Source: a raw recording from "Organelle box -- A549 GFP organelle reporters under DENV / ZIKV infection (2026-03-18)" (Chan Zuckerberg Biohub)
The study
Live A549 human lung adenocarcinoma cells, each well carrying one GFP-tagged organelle marker, were imaged in 3D every 6 h on a spinning-disk confocal. There were two uninfected wells, one dengue-infected well and one Zika-infected well for this marker. The collection allows organelles and cell shape to be compared across these conditions.

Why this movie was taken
It is one of nine fields from dengue well C1; nobody chose it for what it shows. Left: GFP-tagged MAP4, a marker for microtubules, as a maximum projection that may not span the cells' whole depth (gamma 0.7, fixed contrast; the brightest parts can saturate). Right: label-free phase of the same field, one plane, reconstructed from brightfield. There are four frames, at 0, 6, 12 and 18 h after the first; scale 0.353 µm per pixel. Virus was added a few hours before filming; exact time and dose are not given. No channel reports which cells are infected. Cells can move, divide or detach unseen between frames. Bleaching, drift and focus are uncorrected. Fields of one well may overlap and are not independent replicates.

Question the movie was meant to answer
Do the MAP4-GFP pattern, cell shape and cell number change over 18 h in a dengue-exposed well, and does any change differ from uninfected wells?

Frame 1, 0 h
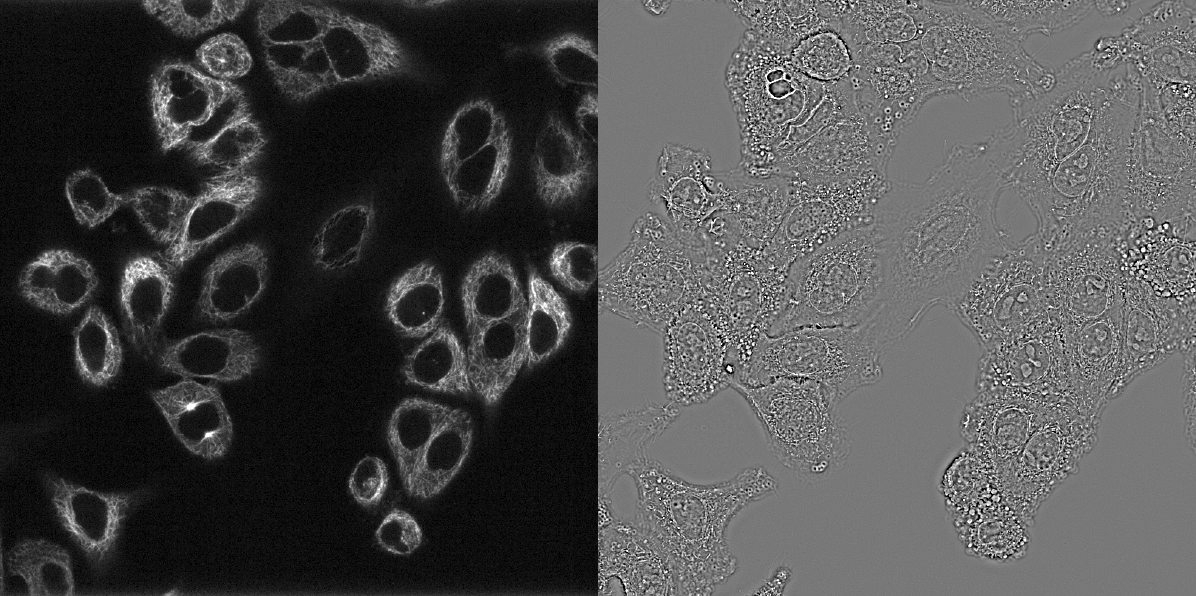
These A549 lung epithelial cells are in a dengue-exposed well, each carrying GFP-tagged MAP4, which binds along microtubules and so reports the array that positions organelles, carries vesicles and, in mitosis, becomes the spindle. Dengue copies its RNA on remodelled ER membranes, and in other work flaviviruses, Zika most clearly, reorganise microtubules and intermediate filaments around these sites. The series asks whether infection alters the array, cell shape or cell number.

Only hours after virus addition, most cells hold an ordinary interphase network: fine filaments weave around nuclei that exclude MAP4, with denser bundles along one side in some elongated cells. Phase shows spread, attached cells in islands, with lamellae reaching well beyond the MAP4 signal; the projection may miss these thin edges, so perinuclear enrichment cannot be read as viral collapse. One cell has two intense foci on opposite sides of its nucleus, probably separated centrosomes building asters in prophase, suggesting that the population is cycling. A few small, rounded, granular cells could be dividing, newly divided or stressed. Several cells contain two nuclear voids, either binucleate cells or tightly apposed neighbours. Nothing here identifies infected cells, and uninfected wells are needed to attribute any later change to dengue.

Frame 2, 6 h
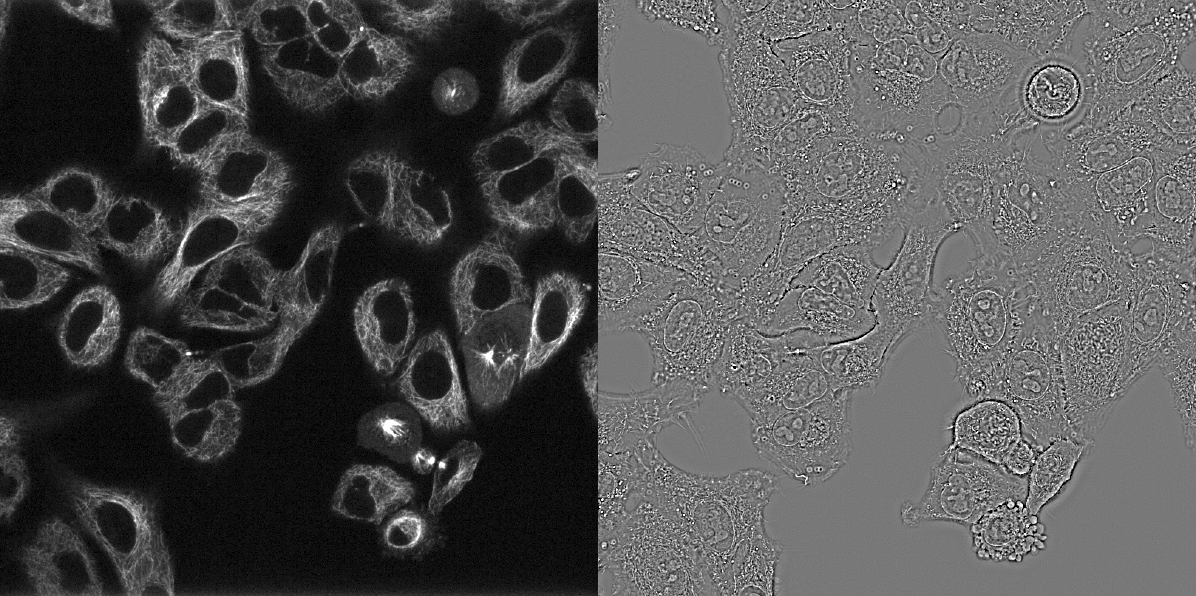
The population is still cycling, and the clearest change in the MAP4 array is mitotic rather than viral. Three cells now have spindles or asters. In each, the interphase filaments have largely gone and MAP4 fills the cytosol as haze around bright poles, as expected when mitosis shortens microtubules and CDK1 phosphorylation weakens MAP4 binding. One is fully rounded in phase; another, with two asters beside an interphase neighbour, has barely rounded, probably prometaphase. That pair probably occupied the two-void outline seen earlier, which favours apposed cells over one binucleate cell, since nuclei sharing cytoplasm usually enter mitosis together.

Other cells are finishing division. In the lower island a small round cell and an elongated one face each other across two intense MAP4 spots with a narrow dark gap between them, the look of a midbody, where bundled microtubules hold daughters together until abscission. A second bright spot on a thin strand joins two cells beside where the earlier two-aster cell stood, so that cell may have divided, though its daughters cannot be identified.

More cells occupy the field and the sheet has closed some gaps, consistent with division plus migration. A small, already granular cell with a dense MAP4 ring is blebbing, from stress, death or poor spreading. Other cells keep ordinary networks, so no dengue-specific collapse is evident.

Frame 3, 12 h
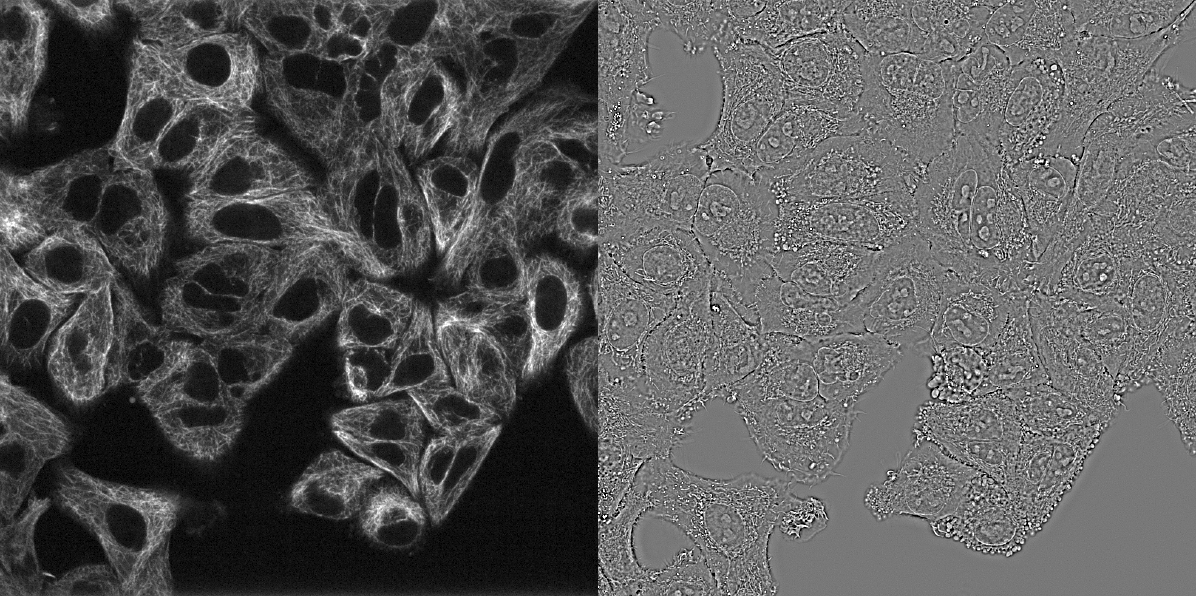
The mitotic cells seen at 6 h are no longer in mitosis, and no new spindle has replaced them. Where two stood in the lower island, flat interphase cells now lie side by side, some with paired nuclei, probably daughters that rebuilt their arrays as CDK1 activity fell. The blebbing cell there is probably the one now flatter, with a clear nucleus, a dense MAP4 ring and small blebs still along its margin, so it may have been respreading rather than dying.

Cells are more crowded, and MAP4 filaments now reach margins that were dark before: MAP4 signal covers about three quarters of the cell area, up from about half at 6 h. Phase already showed those lamellae at 6 h, and two uninfected fields gain coverage over the same interval, though less, so a projection sampling deeper toward the substrate, or ordinary spreading, could explain much of this without dengue. Two nuclear pairs are divided by one thin MAP4 strand, suggesting binucleate cells.

A newly blebbing, granular cell in the lower island may be stressed or dying, and a few shrunken remnants lie at the sheet's edges; dengue is one possible cause among several. Most arrays remain extended, without general perinuclear collapse.

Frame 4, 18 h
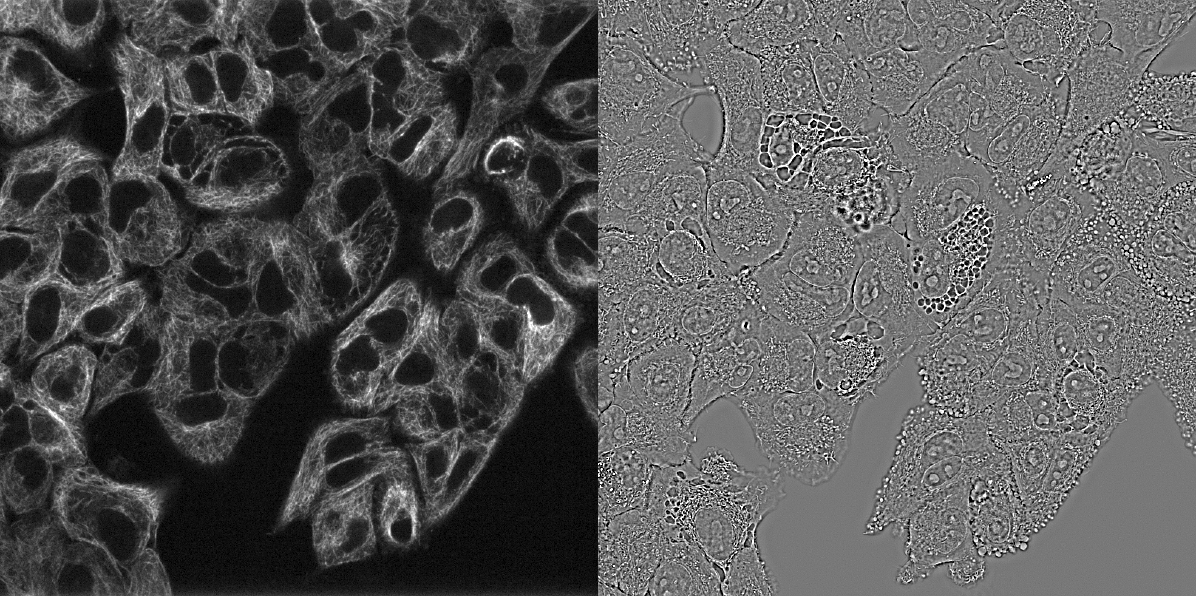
Several cells have become heavily vacuolated, the most distinct change so far. Phase shows packed, clear-walled compartments in at least four cells, including central neighbours where no comparable clusters were evident at 12 h; in the central cell they are mostly about 2 to 4 µm across. There the vacuoles have displaced the microtubules rather than dissolved them: MAP4 filaments radiate from a bright focus beside the nucleus, probably the centrosome, and thread between dark spaces to a thin cortical rim. Since an interphase nucleus remains, this is not a spindle.

The vacuoles could be swollen ER, as described in Zika-infected cells (PMC6971992), or enlarged endosomes or macropinosomes. No such packed clusters formed by 18 h in two uninfected fields, but they were also missing from two other fields of this dengue well. Late dengue infection of a few cells is therefore plausible, while local stress or crowding could do the same.

Another cell carries an intense, compact MAP4 ring and granular cytoplasm, probably rounding or dying. Elsewhere MAP4 filaments reach about as far into the lamellae as at 12 h, so the extended network has persisted and no general collapse has begun. The upper gap has nearly closed, and no clear spindle is visible.

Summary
MAP4 binds along microtubules, so its tagged form reports how these A549 cells organise the array that moves vesicles and organelles and separates chromosomes. At 0 h most cells held an interphase network around MAP4-free nuclei, and one had two bright foci, probably separating centrosomes. At 6 h three cells had exchanged that network for spindles or asters, with MAP4 haze through the cytosol, and two further pairs were joined by midbody-like MAP4 bridges, so cells were completing division. By 12 h the three had left mitosis and flat interphase cells occupied the lower island. Cells became more crowded and largely closed the upper gap by 18 h, through division, migration or both. A few cells blebbed, shrank or became granular, possibly dying, but one blebbing at 6 h had partly respread by 12 h. At 18 h at least four cells contained packed vacuoles, with microtubules threading around them. Elsewhere extended networks persisted. The wider MAP4 reach at 12 and 18 h may partly reflect sampling depth.

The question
The movie answers this partly. Nuclei in the field rose from about 36 to about 65 between 0 and 18 h, although migration and drift prevent treating this as growth rate; two sparser uninfected fields rose by a broadly similar factor, roughly 1.6 to 1.7. Cell shape changed in two ways: transient mitotic rounding (6 h) and, most distinctly, vacuolation of a minority (18 h). MAP4 reorganised in mitotic and vacuolated cells, but no general perinuclear collapse developed. MAP4 signal spread from about 40% to 73% of the cell area; the uninfected fields also rose, from about 34% to 50%, so the direction is not specific to dengue. Blebbing cells also occur without virus. The packed vacuoles are the one difference: the two uninfected fields lacked them, but so did two other fields of the same dengue well. With infected cells unidentified, densities unequal and one dengue well, dengue remains one possible cause of the vacuoles, not a demonstrated one.

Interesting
1. Vacuoles, mostly 2 to 4 µm across in the central cell, displace microtubules without dissolving them (18 h); in that cell filaments radiate from a probable centrosome. Swollen ER, as reported for Zika (PMC6971992), endosomes or macropinosomes are candidates. The displacement is fairly certain, the origin unknown. At 0 h one upper-island cell already had a few large, clear-walled compartments, gone from that island by 6 h, so a reversible baseline tendency is possible. Test with ER and endosome markers, dextran uptake and viral-antigen staining, against uninfected wells.

2. Spindles or asters, three at 6 h, are absent at 12 and 18 h despite more cells. A block across the dengue well is unlikely, because other fields of it hold rounded mitotic cells at 18 h, as does an uninfected field. Local crowding or chance could explain the absence; confidence is low with so few events. Test with EdU and phospho-histone H3 at matched density, plus imaging every few minutes.

3. Paired nuclei divided by a thin MAP4 strand appear from 0 h onward, so some cells may be binucleate from failed cytokinesis, or by fusion. Similar pairs occur in uninfected cells, so infection is not needed. Confidence is moderate to low, since tightly apposed cells look similar. Test with membrane and DNA labels and lineage tracking.

